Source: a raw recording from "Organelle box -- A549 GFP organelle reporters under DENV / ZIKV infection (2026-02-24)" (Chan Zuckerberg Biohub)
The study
Live human lung adenocarcinoma A549 cells, each well carrying one GFP-tagged organelle marker, were imaged in 3D every 6 h on a spinning-disk confocal in two uninfected wells, one dengue-infected and one Zika-infected condition. The collection allows organelles and cell shape to be compared across conditions.

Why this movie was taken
It is one field of an uninfected control well (B4), and nobody chose it for what it shows. Left: GFP-tagged ATG101, a marker for autophagosome formation sites, as a maximum projection that may not span the full cell depth; gamma 0.7, fixed contrast, brightest parts can saturate. Right: label-free phase of the same field, one plane. 0.352 µm per pixel. There are only 4 frames, at 0, 6, 12 and 18 h after the first; filming in the experiment began a few hours after virus was added to the infected wells. Cells can move, divide or detach unseen between frames. Bleaching, drift and focus are uncorrected. Virtual-stain channels are not shown. Fields of one well may overlap and are not independent replicates.

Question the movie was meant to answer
Without virus, what do the ATG101 signal and the cells look like over 18 h, and does anything change, as a baseline for the infected wells?

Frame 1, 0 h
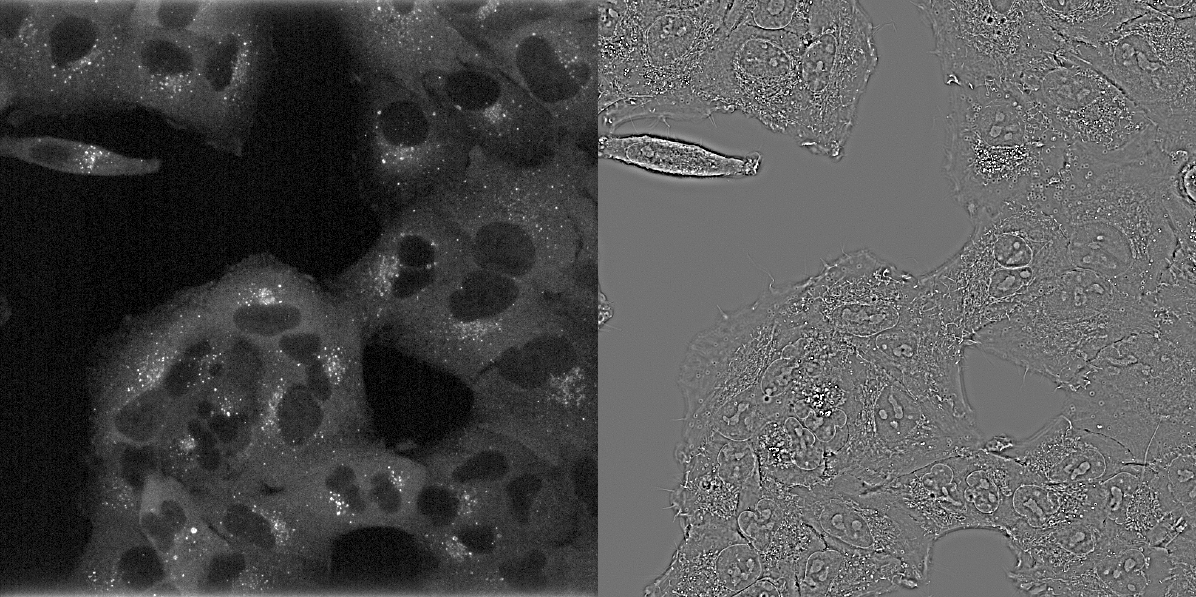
These A549 cells, a lung adenocarcinoma line with alveolar type II features, are running housekeeping autophagy while growing as spreading epithelial sheets. ATG101 binds ATG13 in the ULK1 kinase complex, with FIP200. From other work, mTORC1 restrains this complex in fed cells; when it is released, the complex gathers on ER-associated sites and starts a phagophore, and its ATG13 leaves after about 3 minutes [PMC7138195]. Six-hour sampling therefore cannot follow single initiation events, only how much ATG101 is clustered and where. Flaviviruses remodel the ER and engage autophagy, so this well asks what drifts without them.

Now most ATG101 is diffuse in the cytosol and weaker in the nuclei, as expected if most of it is not on membranes; the complex keeps the same composition in fed and starved cells [PMC3330011], so diffuse need not mean unassembled. Nearly every cell also holds small puncta, often massed on one side of the nucleus, where some cells are granular in phase. These may be basal initiation sites, but autofluorescent lysosomes or lamellar bodies could contribute, and puncta alone do not measure flux.

The cells look healthy: flat, with clear nucleoli, and the large island extends a thin, ruffled lamella into open substrate. Nuclei crowd its interior, beside two coarsely granular patches. A slender, thicker cell lies apart in the gap, reaching the edge of the field, its puncta gathered beside the nucleus, probably poorly spread or migrating.

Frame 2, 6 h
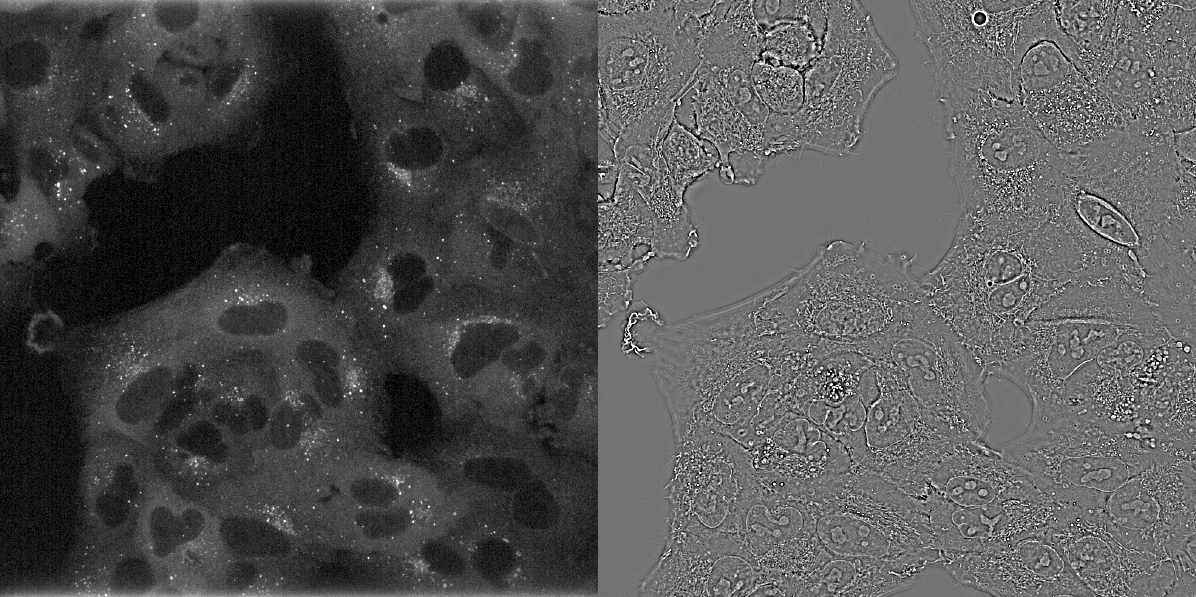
The epithelial sheets are closing over bare substrate while at least one cell is probably dividing. Inside the upper island two rounded cells press together across a narrow, ATG101-poor cleft, each with small ATG101-poor patches near its centre. They look like daughters in late mitosis, the patches being condensed chromosomes, though no DNA label confirms it.

Bare substrate falls from about 25% to 17% of the field. The opening beside the main island has shrunk to under half its area, its margin now smoothly curved; a lower one, cut by the field edge, is nearly covered by thin lamella. Known routes are lamellipodial crawling, which leaves rough edges, and actomyosin purse-string contraction, which smooths them [PMC4510701]; six-hour gaps cannot separate them. The main island has sent a protrusion toward the neighbouring cells, ending in a curled, folded rim, where ATG101 signal probably reflects thicker cytoplasm in a ruffle. The slender lone cell is no longer recognisable among the several cells now in that region.

ATG101 remains mostly cytosolic, with puncta beside nuclei. In the leading cell the compact cap has become a sparser cluster along the nucleus. Away from free margins, detectable puncta are about a fifth less dense, while diffuse signal does not fall. Other uninfected fields show the same early drop, perhaps settling after handling, cell flattening, or bleaching of an autofluorescent part. That argues against a starvation-like rise, though not against altered flux.

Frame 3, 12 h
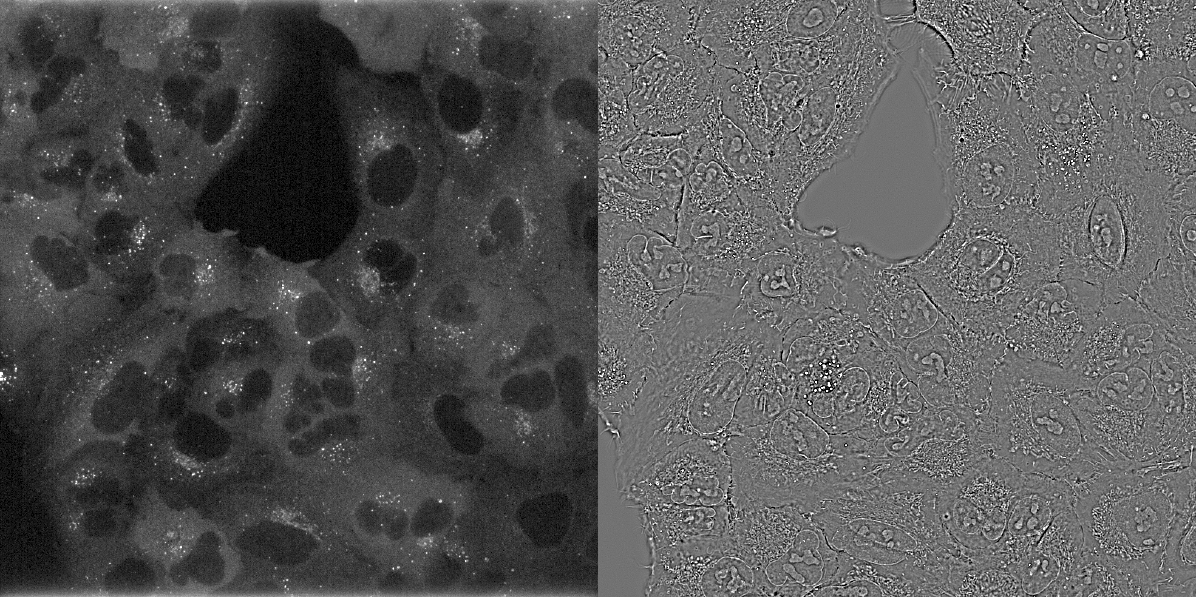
The upper and main islands have joined into one epithelial sheet, leaving a tapering gap between the upper fronts and a bare strip along the sheet's outer edge, together about 6% of the field. The smooth-edged opening inside the lower sheet has closed. Cells now fill the former free margin between the islands, and the curled protrusion is gone, probably absorbed as the fronts met. At the base of the tapering gap the margin bears small jagged ruffles, which favours crawling there, though a purse-string could still have closed the smooth opening. Where the rounded pair lay in the upper island, two further nuclei now sit in flat cytoplasm between the same neighbours, as expected if that division finished and the daughters respread. Migration, spreading and division could all have supplied the covering cells.

ATG101 keeps its basal arrangement: mostly cytosolic, with punctate clusters beside many nuclei, including in the cells filling the junction. One cell near the old front appears to keep its cluster on the same side of its nucleus, consistent with a perinuclear membrane compartment. Individual initiation sites probably turned over unseen, and a lysosomal contribution remains possible. Puncta density away from free edges is almost unchanged since 6 h, so increasing contact brings no field-wide rise, while confluence itself is a moving baseline for the infected wells.

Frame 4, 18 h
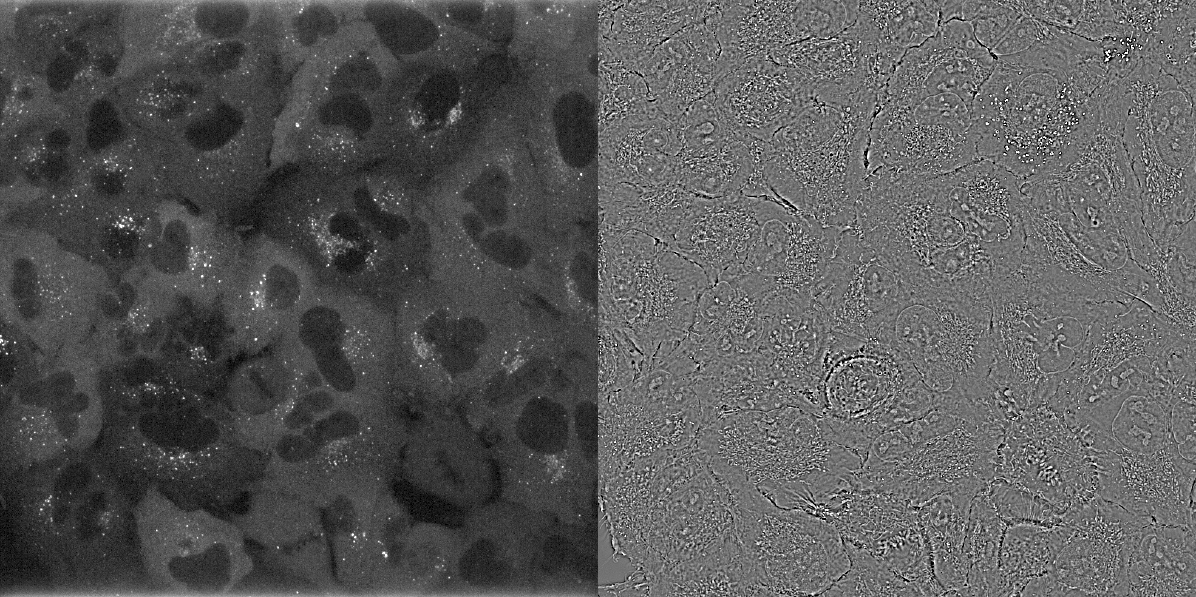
The A549 cells have almost completed a confluent sheet: the tapering gap is closed and the bare strip at the sheet's outer edge is reduced to a small corner, well under 1% of the field. A low-signal band remains where fronts met, but phase shows cell material across it, so it is probably thin lamella rather than ATG101 loss.

Two cells have rounded up within the sheet, one ringed by a sharp edge and the other by spiky, retraction fibre-like margins. Each has a faint bar of weaker ATG101 signal, suggesting condensed chromosomes at metaphase, though no DNA label confirms it. Proliferation therefore probably continues at confluence. The spiky cell holds almost no bright puncta; the ringed one is less clear, because a crescent of puncta along one side may belong to a neighbour. Nearby separated borders may reflect rounding or local contraction.

ATG101 remains mainly cytosolic, with perinuclear clusters. Some cells hold coarser or more widely spread puncta, but others hold few. Puncta density away from free edges is only slightly lower than at 12 h, which suggests a broadly stable basal organisation as the sheet closes, though not necessarily stable flux. Infected wells should be compared at matched time, density and cell-cycle state.

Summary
These uninfected A549 cells keep a basal autophagy-initiation machinery while their epithelial islands merge. From other work, ATG101 stabilises ATG13 in the ULK1 complex [PMC3330011], which is recruited briefly to ER-associated membrane to start an autophagosome when mTORC1 restraint eases or other signals demand it. Here most ATG101 stays in the cytosol, with puncta clustered beside many nuclei at every time point.

At 0 h, flat cells with ruffled free margins surround open substrate, about 25% of the field. By 6 h (17%) one opening in the lower sheet is nearly covered and another has shrunk to a smooth-edged hole. By 12 h (6%) that hole is closed and the islands have joined around a tapering gap, and by 18 h almost all substrate is covered. Crawling and spreading probably did much of the work, with division and possibly purse-string contraction contributing. A probable late-mitotic pair at 6 h, followed by two nuclei in its place at 12 h, and two rounded, probably metaphase cells at 18 h suggest that proliferation continues throughout.

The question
The movie answers it partly. All four frames show the same arrangement: diffuse cytosolic ATG101, weaker in nuclei, with small perinuclear puncta that vary from cell to cell. Detectable puncta are not perfectly constant: away from free margins their density falls by about a fifth between 0 and 6 h, then changes little to 18 h, while diffuse signal does not fall. Three other uninfected fields show an early drop of roughly a fifth to a third, so a similar fall in an infected well need not be viral. Settling after handling, flattening, focus or bleaching of an autofluorescent part could cause it. The larger change is the tissue, from separated islands to a joined sheet at 12 h and near-confluence at 18 h, without widespread rounding or loss of cells. Six-hour sampling misses individual initiation events, and puncta do not measure flux. One field cannot represent the well, so infected cells need density- and time-matched comparison.

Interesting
1. Several cells in the lower island hold clusters of small, rounded, ATG101-poor compartments, clear from 0 to 12 h and still present at 18 h. In phase several have nuclear-type outlines with nucleolus-like bodies inside, so lobed or multiple nuclei, perhaps from faulty division, are more likely than vacuoles. I am fairly sure of the pattern but not of its cause. DNA and lamin labels, with imaging every few minutes through mitosis, would settle it.

2. Of the two probable metaphase cells at 18 h, one has almost no bright puncta; the other is not clearly depleted. Imaging of early, short-lived markers supports CDK1-linked repression of autophagy initiation in mitosis [PMC7138195], whereas another study reports that CDK1 phosphorylation of ULK1 and ATG13 promotes mitotic autophagy [PMC7282624]. Rounding and projection could also obscure puncta, so confidence is low. Counting puncta in 3D with a DNA label, with and without brief CDK1 inhibition, would test it.

3. A coarse granular patch persists at about the same place in the lower island from 0 to 12 h, without a matching massive ATG101 cluster. It could be lipid droplets, lamellar bodies or lysosomes; continuity in one cell is likely but unproven. Neutral-lipid dye, LAMP1 and ABCA3 labelling would identify it, and untagged cells would reveal autofluorescence.

